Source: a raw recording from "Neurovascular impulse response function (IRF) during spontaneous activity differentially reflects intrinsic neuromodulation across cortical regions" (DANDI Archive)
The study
The authors use widefield imaging of dorsal cortex in awake, head-fixed mice to compare spontaneous population calcium activity, neuromodulator release and haemoglobin changes, while tracking arousal by pupil, whisking and body movement. Single cells are not resolved.

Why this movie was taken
It is a resting-state recording without stimulus, from a collection made to relate neuronal activity to blood signals across arousal states; it was not chosen for its content and may be uneventful. Female Thy1-jRGECO1a mouse with implanted cannula; window over one hemisphere, anterior up (picture may be rotated or mirrored). Left: neuronal calcium (jRGECO1a). Middle: norepinephrine (GRAB-NE). Right: total haemoglobin (blood volume; dilating vessels brighten). All show the same field as change from each pixel's clip median: brighter is more. Black to white: calcium -6.5 to +13.3% dF/F, GRAB -3.0 to +3.6% dF/F, haemoglobin -2.3 to +3.5 uM. Clip 0-54 s, 0.3 s per frame; in the middle and right panels alternate frames are interpolated. Fluorescence was corrected for haemoglobin absorption, but vessel artefacts can remain; motion and bleaching were not corrected. Smoothed; no scale bar. Recorded pupil (2 s means) spans 30-41% of eye diameter, higher around 14-18 s and 48-54 s.

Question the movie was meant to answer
How do spontaneous calcium, norepinephrine and blood volume vary over the cortex, and does their relation depend on neuromodulation?

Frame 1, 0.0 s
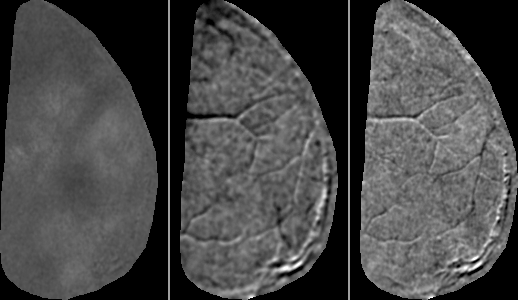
The dorsal cortex of one hemisphere in an awake mouse is idling, with no stimulus driving it. In Thy1 lines jRGECO1a is mainly in excitatory pyramidal neurons, so each point in the calcium map pools spikes and dendritic activity from many cells and their neuropil. GRAB-NE reports extracellular norepinephrine, released by widely branching axons of locus coeruleus neurons, which fire more as arousal rises. Haemoglobin reports blood volume, set largely by smooth muscle of pial and penetrating arterioles. In other work, local activity dilates these vessels about a second later, whereas norepinephrine can constrict them; the experiment asks how the two influences combine as arousal drifts.

At this moment the pyramidal population is near its typical level for the clip: calcium is almost uniform, with only slightly higher activity in anteromedial and lateral patches, probably motor and somatosensory cortex, and a quieter zone between them. Norepinephrine looks near or slightly below its median, lowest at the anterior tip, and blood volume is close to its median, so no large arousal event is evident. The paired dark and light edges along the pial vessels, present in both the norepinephrine and haemoglobin maps, suggest that the brain has shifted slightly, rather than that these vessels have dilated or constricted.

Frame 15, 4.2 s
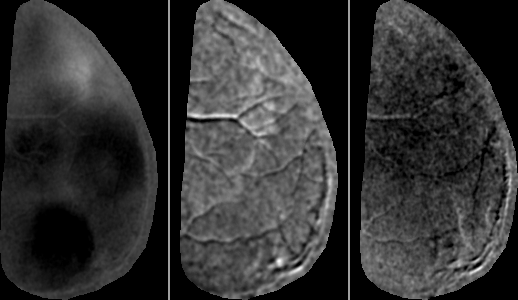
The cortex has moved from near-uniform idling into strong, region-specific swings of pyramidal activity. The posterior patch, probably visual cortex, is active from 1.2 to 1.8 s and most at 2.4 s, with medial and frontal populations joining it only briefly at 1.8 s. It falls well below its median by 3.3 s and further by 3.9-4.2 s. Medial and lateral patches, probably somatosensory, also quieten, while a frontal patch becomes the most active. Such synchronous pauses within areas resemble the slow up-and-down fluctuations of quiet wakefulness in other work; shared thalamocortical and recurrent input probably coordinates each area.

Norepinephrine fluctuates rather uniformly, losing about 2% between 2.4 and 3.0 s. That is too fast to be clearance, and frame-to-frame flicker is nearly as large with a mutant sensor, so it neither shows release nor explains the local patterns. Blood volume dips, recovers by 3.0 s, then falls across anterior and central cortex, less so posteriorly. The relatively spared posterior could be a delayed response to its earlier activity, but one episode cannot establish this. The transverse vessel's paired edges reverse polarity in the norepinephrine map, strengthening the case for brain movement there.

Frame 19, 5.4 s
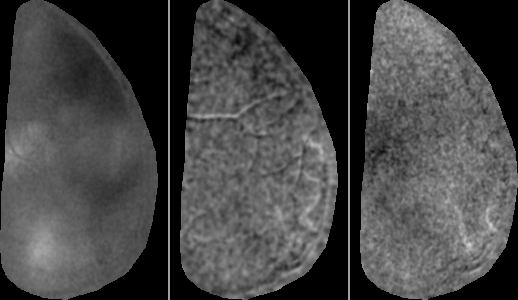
Pyramidal populations keep switching quickly and area by area between high and low activity. The posterior, probably visual, patch partly rebounds from its trough at 4.5 s, is split between an active posteromedial edge and a quiet flank at 4.8 s, falls deeply at 5.1 s and is active again at 5.4 s. A central patch flares at 4.5 s and then stays near median, while its medial neighbour is quiet until 5.4 s. This is faster than the slow fluctuations I suggested earlier; recurrent or thalamocortical rhythms near 1 Hz are likely, but 0.3 s sampling cannot settle frequency or direction of spread.

Norepinephrine drifts slightly down, most anteriorly, so no release burst accompanies these swings. Blood volume recovers broadly, with anterior cortex now at or above its median and central medial cortex still low. The anterior rise follows frontal activity by about a second, and the low zone follows the medial pause, as neurovascular coupling would predict. Reduced norepinephrine constriction could also contribute, and the breadth of the recovery suggests a shared vascular component.

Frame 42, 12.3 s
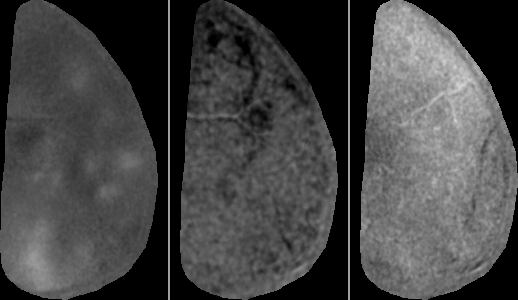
Somatosensory and posterior populations take turns in brief bursts of pyramidal activity, then pause together. A lateral area, probably whisker or face cortex, fires at 6.9 s and more strongly at 9.9 s while the posterior, probably visual, patch is in a trough. At 10.2 s the lateral burst is over and posterior cortex fires strongly, yet by 10.8-11.1 s calcium is low across lateral, medial and posterior cortex. Activity is back near median at 12.3 s, with small lateral foci and a renewed posteromedial patch. Recorded whisking is not raised around 9.9 s, so internally generated activity is more likely than self-touch.

Blood volume rises over the same lateral territory at 7.8 s, 0.9 s after its first burst, as local coupling predicts. No such rise promptly follows the larger 9.9 s burst; the anterolateral rise at 12.3 s is late and extends well beyond the active area.

Norepinephrine and blood volume are often opposed: norepinephrine is low and haemoglobin high at 6.6, 9.0 and 12.3 s, with the reverse at 7.2 s, but both are low at 10.2 s. Changing vasoconstriction would fit, but so would incompletely corrected haemoglobin absorption, especially since the anterior norepinephrine decrease at 12.3 s partly traces vessels.

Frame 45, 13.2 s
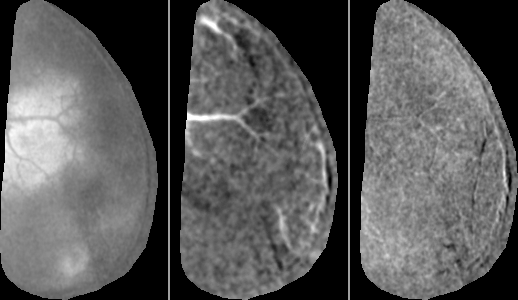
The medial cortex switches abruptly from quiet to the strongest, broadest pyramidal activation so far, as the mouse begins to move. Its medial zone is still below median at 12.6 s, with only a small focus just posterior to it, yet by 12.9 s a continuous territory is strongly active, probably medial motor plus limb and trunk somatosensory cortex. Motor commands and sensory feedback could recruit these areas together, faster than the sampling can order them. By 13.2 s activity persists, posterior cortex is moderately raised with a discrete posterolateral focus, and lateral cortex follows weakly. Recorded body movement and whisking both about double in the two-second average that contains this onset, although those averages cannot say whether movement or firing came first.

Norepinephrine recovers from its low toward median, possibly the start of locus coeruleus release; the bright vessels are more likely blood or motion artefact. Blood volume falls, most anteriorly, ending the earlier rise. Any dilation caused by this medial burst has not yet appeared.

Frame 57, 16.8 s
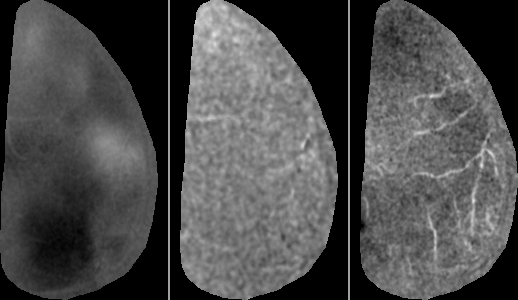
Medial cortex sustains its activation for nearly three seconds, and the blood supply responds. Pyramidal calcium peaks at 13.8 s, persists through 15.6 s and collapses by 16.2 s, longer than the earlier swings and plausibly a movement bout. Blood volume first dips broadly at 13.8 s, rises by 14.4 s and peaks at 15.0 s over the active medial territory, about two seconds after calcium onset: clear neurovascular coupling. Branches converging from the lateral side, probably middle cerebral arteries, brighten well outside the active area, suggesting dilation conducted upstream through endothelium. The medial transverse vessel does not brighten, so it is probably a vein.

Norepinephrine ends modestly and almost uniformly raised, highest anteriorly, where blood volume falls below median. With the large pupil, this fits arousal-linked release and constriction, though residual haemoglobin absorption probably explains the medial norepinephrine dip at 15.0 s. As the bout ends, posterior cortex rises briefly, then falls into a deep trough at 16.8 s, while a lateral somatosensory patch activates.

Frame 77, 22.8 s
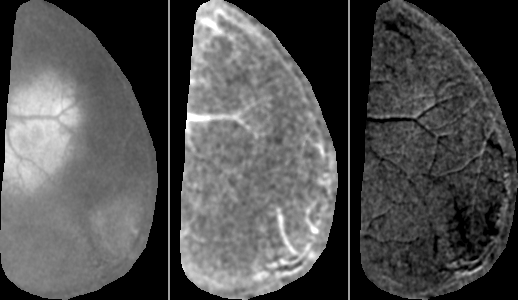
The medial cortex returns to rest-like switching, fires a modest burst, then a second large one that resembles that at 12.9 s. The lateral somatosensory patch falls silent by 17.7 s, while activity persists in a band between it and the quiet posterior, probably visual, area. Medial cortex is quiet from 18.3 to 20.7 s, then rises through 21.0 s to about 5% at 21.6 s in the central part of its burst territory, and subsides by 22.2 s. By 22.8 s its probable motor, limb and trunk territory is intensely active with a sharp lateral border, and a posterolateral focus is again raised. This recurring pairing suggests a shared network, probably engaged by movement, since recorded body movement roughly doubles in the 22-24 s average.

Medial blood volume rises modestly by 22.2 s, compatible with coupling to the smaller burst, but is broadly low at 22.8 s. The fall seems too fast for norepinephrine-driven constriction alone, so brain displacement or imperfect optical correction probably contributes. Norepinephrine is only modestly raised between vessels; its bright vessel edges mirror haemoglobin and are probably artefact. Dilation driven by the large burst has not yet appeared.

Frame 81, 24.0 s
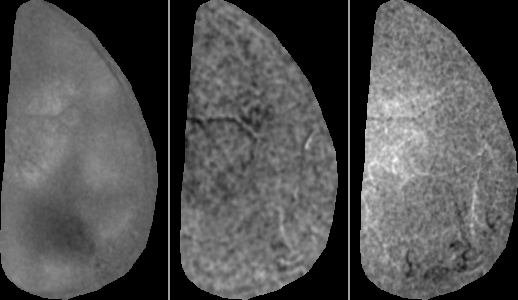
The medial burst ends and its blood response arrives, repeating the sequence of the first burst. Pyramidal activity stays intense through 23.7 s, then falls almost to median by 24.0 s. So rapid a drop suggests that firing stops nearly together across the territory, probably through loss of shared drive or recruited inhibition. Posteromedial and posterolateral foci peak around 23.4 s, and posterior cortex then drops into a trough while lateral areas rise slightly, much as after the earlier burst.

Blood volume recovers broadly, then rises above median over the medial territory at 23.7-24.0 s, little more than a second after the burst was evident. Fine medial branches continuous with the probable middle cerebral arteries are now bright, while the transverse vessel stays dark, consistent with arteriolar dilation and again with a vein. This second, spatially matched rise strengthens the case for neurovascular coupling.

Norepinephrine falls, most where haemoglobin rises, and the transverse vessel reverses from bright to dark; residual absorption or motion therefore probably explains much of this.

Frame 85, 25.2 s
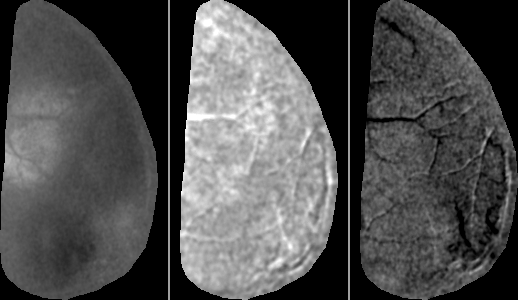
The medial cortex pauses for about a second, then fires a much weaker burst, while the blood response to the previous burst is wiped out. Pyramidal activity first shifts toward lateral cortex as the posterior trough briefly fills, then declines widely; by 24.9 s the medial, lateral and posterior patches are all quiet. Medial calcium rises by 25.2 s, strongest beside the midline but only about a third as high as in the large bursts. It returns to part of the same territory, as repeated recruitment of one network would, yet recorded body movement and whisking are not raised on average at this time, so renewed movement is less clear as the cause.

Norepinephrine rises nearly everywhere, mostly between 24.6 and 25.2 s, including between vessels, so a locus coeruleus volley accompanying arousal is plausible. Because 24.9 s is interpolated, its order relative to the burst is unclear.

Blood volume is already falling at 24.6 s, before the calcium rise, so local firing did not start the fall. Fading dilation, then venous emptying or brain displacement, could explain its speed; norepinephrine constriction may contribute. The transverse vessel's mirrored change shows that residual absorption inflates the norepinephrine signal.

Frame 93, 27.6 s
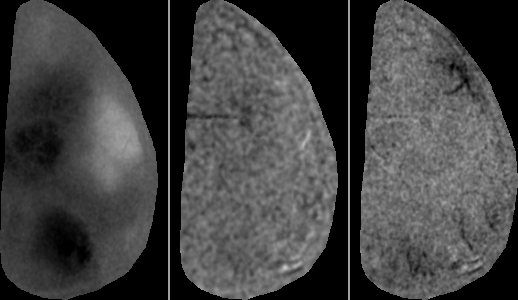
Medial cortex's weak burst is gone within 0.3 s, and pyramidal activity returns to alternating between areas. Calcium is near median there by 25.5 s and below it by 26.1 s. Posterior, probably visual, cortex is in a trough at 25.5 s, recovers at 25.8 s and falls far deeper by 26.1 s, leaving active populations between the two and laterally. Both quiet areas rebound together at 26.7 s, 0.9 s after the last posterior recovery, then are silent again by 27.0 s, favouring shared, roughly 1 Hz recurrent or thalamocortical drive. By 27.6 s lateral somatosensory cortex is strongly active; recorded whisking is not raised on average, so this too may be internally generated.

Norepinephrine drops from its peak to near median by 25.8-26.1 s. Such rapid loss is hard to reconcile with reuptake and sensor unbinding, so my suggested locus coeruleus volley now looks weaker; residual absorption or motion probably made much of that peak.

Blood volume recovers to just above median, dips again around 26.4-26.7 s, then rises by 27.6 s without a distinct medial response, so this weak burst does not repeat the earlier coupling clearly. Posterior blood volume stays low after its calcium trough, as coupling predicts; the dark anterolateral branches could reflect constriction or displacement.

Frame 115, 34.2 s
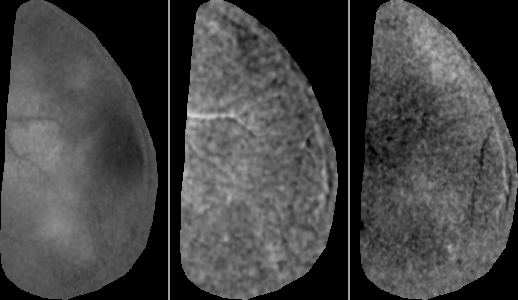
Pyramidal activity keeps trading between territories, broken by one large lateral burst that leaves a matching trace in the blood. Lateral somatosensory cortex drops from its burst into a trough by 28.5 s as posterior, probably visual, cortex rises, then posterior cortex falls deeply by 29.7 s and medial cortex is briefly active at 30.3 s. At 31.5 s a continuous frontal, central and lateral territory fires far more strongly than in the earlier lateral bursts, with a sharp posterior border, and is silent again by 31.8 s. So brief an event suggests one synchronous volley, perhaps with movement, which is raised in that two-second average. By 33.0 s a bordered oblique band, probably barrel and parietal cortex, fires between quiet medial and posterior areas, and its central part is active again at 33.9 s. By 34.2 s medial and posteromedial cortex are active and lateral cortex is silent.

Blood volume rises at 32.4 s over the territory that fired 0.9 s earlier, the clearest sign of local coupling here, although it lasts under a second. It is low medially at 33.0-34.2 s, following the medial pause, with a central patch spared.

Norepinephrine and much of the blood-volume map are both low at 33.0 s, so neither constriction by norepinephrine nor residual absorption explains every fluctuation. Norepinephrine then rises between vessels by 34.2 s, though the bright transverse vessel is probably artefact.

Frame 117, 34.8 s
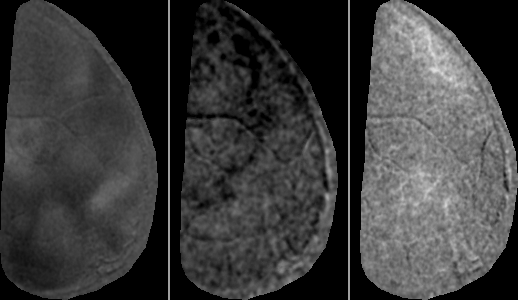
Pyramidal activity shifts again as the medial and posteromedial populations lose their shared drive. Calcium falls broadly by 34.5 s, leaving a small focus beside the midline. By 34.8 s the posteromedial edge is in a trough, while a sharply bounded posterolateral patch, probably barrel or neighbouring parietal cortex, is active where lateral cortex was quiet just before.

Blood volume rises nearly everywhere within 0.6 s, even over areas going quiet, so local firing cannot explain most of it; shared vascular change or brain displacement is more likely. The central patch, however, grows into fine bright branches where cortex fired 1.8 s and again about 0.9 s earlier, which strengthens the case for local arteriolar dilation.

Norepinephrine appears to drop well below median, most anteriorly. Release of constriction could help the blood-volume rise, but the drop follows vessels and the transverse vessel flips from bright to dark, so residual absorption or motion probably dominates, and the rise I noted at 34.2 s is likewise doubtful as release.

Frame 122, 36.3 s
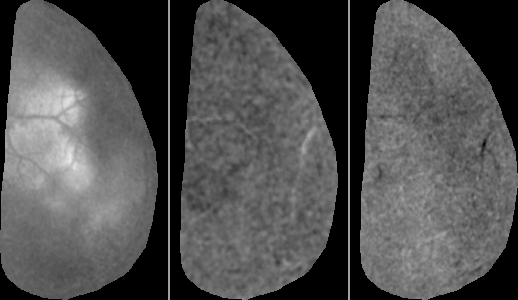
Medial cortex fires another large burst, recruited as abruptly as before. It is moderately active from 35.1 to 35.7 s. Posterior, probably visual, cortex is briefly active at 35.4 s, then falls into a sharply bordered trough by 36.0 s while lateral cortex is moderately raised. By 36.3 s the probable motor, limb and trunk territory is intensely active, the posterolateral focus rises with it and the trough fills. The recurring pattern strengthens the case for one shared network, and recorded body movement and whisking are both high on average around this time, so movement probably engages it. Pial vessels crossing the active tissue stay dark because they shade its fluorescence.

Norepinephrine recovers to about median by 35.4 s, then dips slightly, so no obvious release surge precedes this burst. The bright lateral vessel mirrors its dark haemoglobin counterpart and is probably artefact.

Blood-filled central branches persist to 35.7 s, then fade, as a transient dilation after the earlier central firing would. Anterior blood volume falls from well above median to close to it as the burst begins, as in earlier bursts, but that map is interpolated here, so exact order is unclear. No medial dilation has appeared yet.

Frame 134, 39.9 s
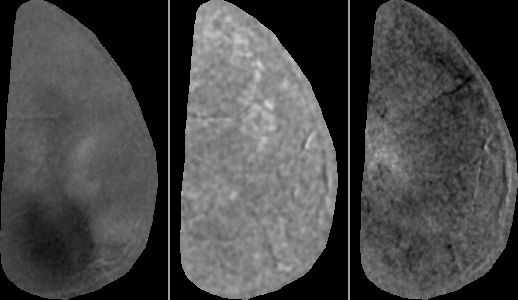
Medial cortex fires twice in close succession, then the blood response splits into a local rise inside a wide fall. The first burst retreats toward the midline as posterior, probably visual, cortex peaks at 36.6-36.9 s, and both are near median by 37.5 s. The network re-ignites by 37.8 s, and at 38.4-38.7 s its posterior part beside the midline, probably limb and trunk cortex, is as active as in the first large burst. By 39.9 s firing has collapsed and posterior cortex is in a deep trough. Recorded body movement and whisking stay high, as the shifted lateral vessel edges also suggest.

Norepinephrine climbs from 37.5 s and remains raised between vessels at 39.9 s, after the bright vessel artefact has mostly faded. With the pupil also wider, this is the most convincing release so far, although low haemoglobin or movement may inflate it.

Blood volume rises over the strongest medial focus from 39.0 s, about a second after the second burst began, while falling elsewhere. The dark anterolateral branches probably constrict. Local dilation overriding norepinephrine-linked constriction would explain both, but the posterior fall could also reflect displacement or venous emptying.

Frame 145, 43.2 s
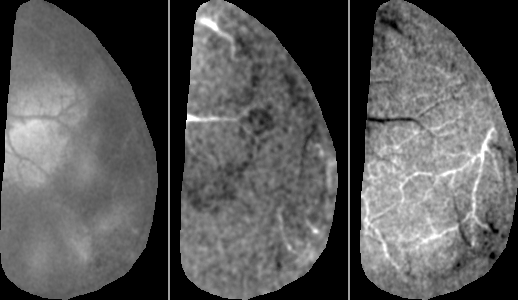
Pyramidal activity sinks across most of the cortex, then rebounds into another large medial burst. The posterior trough is joined by a medial one at 40.5 s, and most areas are quiet by 41.1 s, with only brief patchy recovery before another low at 42.0 s. Posterior, probably visual, and limb or trunk populations reactivate together at 42.3 s, at up to about half the strength of the large bursts. By 43.2 s posterior firing fades while the medial territory is intensely active.

Blood volume stays low through 42.0 s, then climbs steeply. The probable middle cerebral arterial tree brightens first in its lateral trunk, by 42.6 s, and then in its fine branches, as widespread dilation would show. This is too early to be the response to the 43.2 s burst, but it follows the 42.3 s rebound, which may drive part of it, especially posteriorly where the rise is largest. The trunk lies far from the rebounding areas, so relaxing constriction or a conducted signal may also contribute. Unlike at earlier bursts, no fall accompanies this onset.

Norepinephrine dips to median at 40.8 s, is raised again at 41.4-42.0 s, then drops below median, consistent with waning constriction. However, the same central ring and patches flip from bright to dark opposite haemoglobin, so residual absorption contributes and the release I favoured at 39.9 s is less certain.

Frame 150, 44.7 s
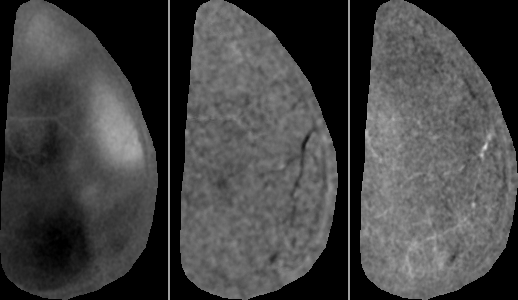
The medial burst peaks and collapses, and pyramidal activity passes to lateral cortex. At 43.5 s the burst recruits a bordering lobe and the posterolateral focus, then retreats. Firing lingers in an anterolateral band by 44.1 s, then calcium is close to median almost everywhere at 44.4 s. By 44.7 s lateral somatosensory cortex, probably whisker or face, fires strongly while medial and posterior populations fall silent, as after the first burst. Travelling activity could explain this handover; a fresh whisking-related drive is less likely because recorded whisking is not raised on average here.

The arterial tree stays blood-filled to 44.1 s, then fades toward median. Blood volume is highest posteriorly and medially, over the tissue active at 42.3-43.5 s, while anterolateral cortex falls, so a local response is probably superimposed on the fading widespread dilation.

Norepinephrine falls further, to its low at 43.8 s, and then stays slightly below median, so renewed release is not what ends the dilation. The persistently dark lateral vessel opposite haemoglobin again indicates residual absorption or motion. The transverse vessel loses its dark haemoglobin signal within 0.6 s, probably through motion, so its darkness was weak evidence for a vein.

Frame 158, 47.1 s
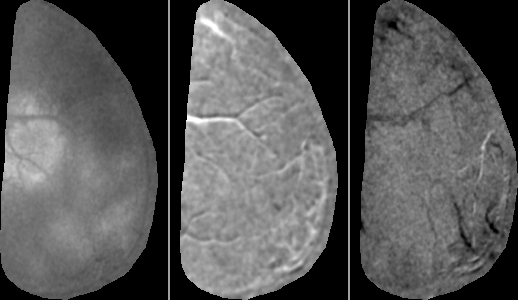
Pyramidal activity passes inward from lateral cortex, fades, then rebuilds into the next large medial burst. The lateral somatosensory population weakens by 45.0 s as central cortex activates, compatible with travelling activity but also with separate areas firing in sequence. Lateral cortex is in a trough by 45.6 s, and a brief posterior, probably visual, recovery to near median at 45.6-45.9 s does not last. Calcium recovers broadly by 46.8 s with a posterolateral streak, then the medial territory, probably limb and trunk, ignites by 47.1 s, again with a sharp lateral border.

Blood volume falls widely to 45.6 s but least laterally, and lateral cortex is above median at 46.2 s while posterior cortex is still below it. That is 1.5 s after the lateral burst and posterior trough, so both a response to firing and the loss of it probably shape the map. Blood volume recovers broadly by 46.8 s, then dips as the medial burst starts.

Norepinephrine rises between vessels by 46.8 s while haemoglobin is also raised, which residual absorption alone would not produce, so early arousal-linked release is plausible. The transverse vessel's flip in haemoglobin by 47.1 s suggests brain movement, although interpolation obscures exact order.

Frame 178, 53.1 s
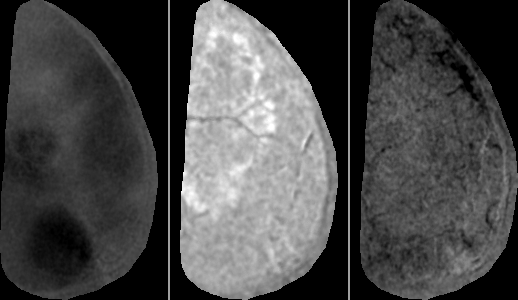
Medial cortex sustains its longest burst yet, then falls silent as the norepinephrine signal surges and blood drains. The probable motor, limb and trunk territory is most active at 47.7-48.3 s with posterior and posterolateral populations, weakens by 50.4 s, re-ignites at 51.0 s, collapses by 51.9 s and flickers once at 52.2 s. By 53.1 s medial and lateral areas are quiet and posterior, probably visual, cortex is in a deep trough. Prolonged movement with arousal, followed by loss of shared drive, would fit the large pupil.

Blood volume dips at 47.4 s, then fills the medial territory and arterial tree by 49.2 s, about two seconds after onset, repeating the coupling seen in the first burst.

Norepinephrine is raised from 47 s, reaches 1.5% by 51.0 s, drops almost to median at 51.6 s and jumps to 2.2% at 52.2 s, strongest anteriorly and present between vessels. The wide pupil and broad spread make this the strongest candidate for release, but so sudden a dip and jump suggest added artefact. A mutant sensor that cannot bind norepinephrine also brightened by about 2% for several seconds when another mouse moved. Blood volume falls again after the renewed firing, with dark anterolateral branches; constriction may be overriding dilation, although displacement could contribute.

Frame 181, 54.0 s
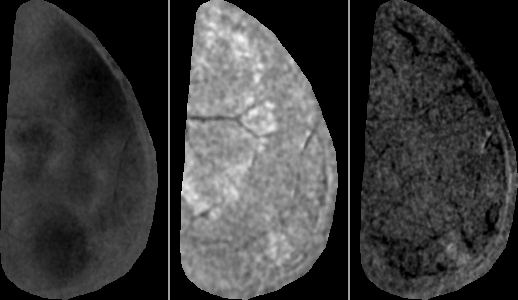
Pyramidal activity rebounds once and falls quiet again, while blood volume keeps dropping after the norepinephrine peak. By 53.7 s central populations rise modestly above median, frontal ones reach it and the posterior trough fills around a small active focus, but a patch beside the midline, probably limb cortex, stays silent. By 54.0 s posterior cortex is back in its trough and an anterolateral area falls deeply, as in earlier roughly 1 Hz switching. The medial network, active in every large burst, takes no part, perhaps still suppressed after its long activation.

Norepinephrine subsides but remains above median, most anteriorly. It falls together with haemoglobin, which inverse residual absorption would not produce, and clearance and sensor unbinding over seconds would. Release near 52.2 s therefore stays plausible, but a norepinephrine-blind mutant sensor showed a comparable rise and decay after movement in another mouse, so it is not proven. The ring and patches that remain bright while haemoglobin is low are residual absorption.

Pial branches darken along their length and tissue blood volume sinks to its lowest of the clip, compatible with arteriolar constriction outlasting norepinephrine's peak, reinforced by low local activity. Displacement may still sharpen the vessels, and the clip ends before any recovery.

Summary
Pyramidal neurons of the awake cortex fire in area-wide ensembles, probably coordinated by recurrent and thalamocortical drive. Their activity can dilate arterioles locally, while arousal-linked norepinephrine may constrict them. From near-uniform activity at 0 s, populations switched within fractions of a second, often leaving posterior, probably visual, cortex in deep troughs (16.8, 27.6, 53.1 s). Medial cortex, probably motor, limb and trunk, fired six large bursts (near 12.9, 22.8, 36.3, 37.8, 43.2 and 47.1 s) and weaker ones at 21.6 and 25.2 s. Its activity followed recorded whisking (r = 0.80) and body movement (r = 0.73). Lateral cortex fired briefly at other times, most broadly at 31.5 s.

Blood volume rose over active medial tissue one to two seconds after several bursts, most clearly at 15.0, 24.0 and 49.2 s, and over lateral cortex about a second after its bursts at 6.9 and 31.5 s. Branches of the probable middle cerebral artery also filled beyond the active tissue, as at 16.8 s. The norepinephrine signal rose modestly by 15.6 s and most near 52.2 s. By 54.0 s it was still raised, blood volume was low almost everywhere and pyramidal activity was mostly quiet.

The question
This movie answers the question partly. Calcium varies fastest and by area. Blood volume combines a delayed local response with broad changes that local firing does not explain (34.8 s, and partly 43.2 s); once the shared signal is removed, local blood volume follows calcium best after 1.2 s. Norepinephrine is more uniform and tracks the pupil (r = 0.85) far better than body movement (r = 0.20), as arousal-linked release would. Between vessels it does not oppose blood volume at the same moment (r = -0.05), but lower blood volume follows about three seconds later (r = -0.35), weak support for constriction.

Three cautions remain. The ring and patches near the vessel fork vary opposite haemoglobin (r = -0.81), so residual absorption is present. A mutant sensor in another mouse brightened by about 2% during movement, as large as the 52.2 s peak; in other work much of a GRAB-NE response was explained by plain GFP (two-photon imaging, PMC12119086). In this mouse under noradrenergic blockade, local coupling persisted, peaking at about 2 s, and blood volume still fluctuated, so neither requires norepinephrine. Dependence on neuromodulation is suggested, not shown; testing it needs many arousal episodes and motion correction.

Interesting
1. The medial network repeatedly ignites within 0.3-0.6 s, with a sharp lateral border and often a posterolateral focus (22.8, 36.3, 43.2 s). A movement-related ensemble is likely: small body movements robustly activate motor cortex in other work (PMC8802326), and movement was recorded here. Aligning bursts to limb and whisker video, then silencing motor cortex or thalamus, would test cause and order.

2. Posterior cortex enters sharply bordered troughs, at times about 0.9 s apart, sometimes while lateral somatosensory cortex is active (16.8, 27.6 s). The troughs are clear; whether they reflect lost thalamic drive, inhibition or local sleep-like pauses is not. Faster imaging with visual cortical and thalamic electrodes could separate these.

3. The arterial tree fills from trunk to fine branches by 43.2 s, too early to be that burst's response but just after a posterior and medial rebound at 42.3 s. Coupling to the rebound, relaxing constriction or dilation conducted through endothelium could explain it; confidence is low because the brain moves. Two-photon diameter measurements, with adrenergic blockade or loss of endothelial Kir2.1 channels, would discriminate.

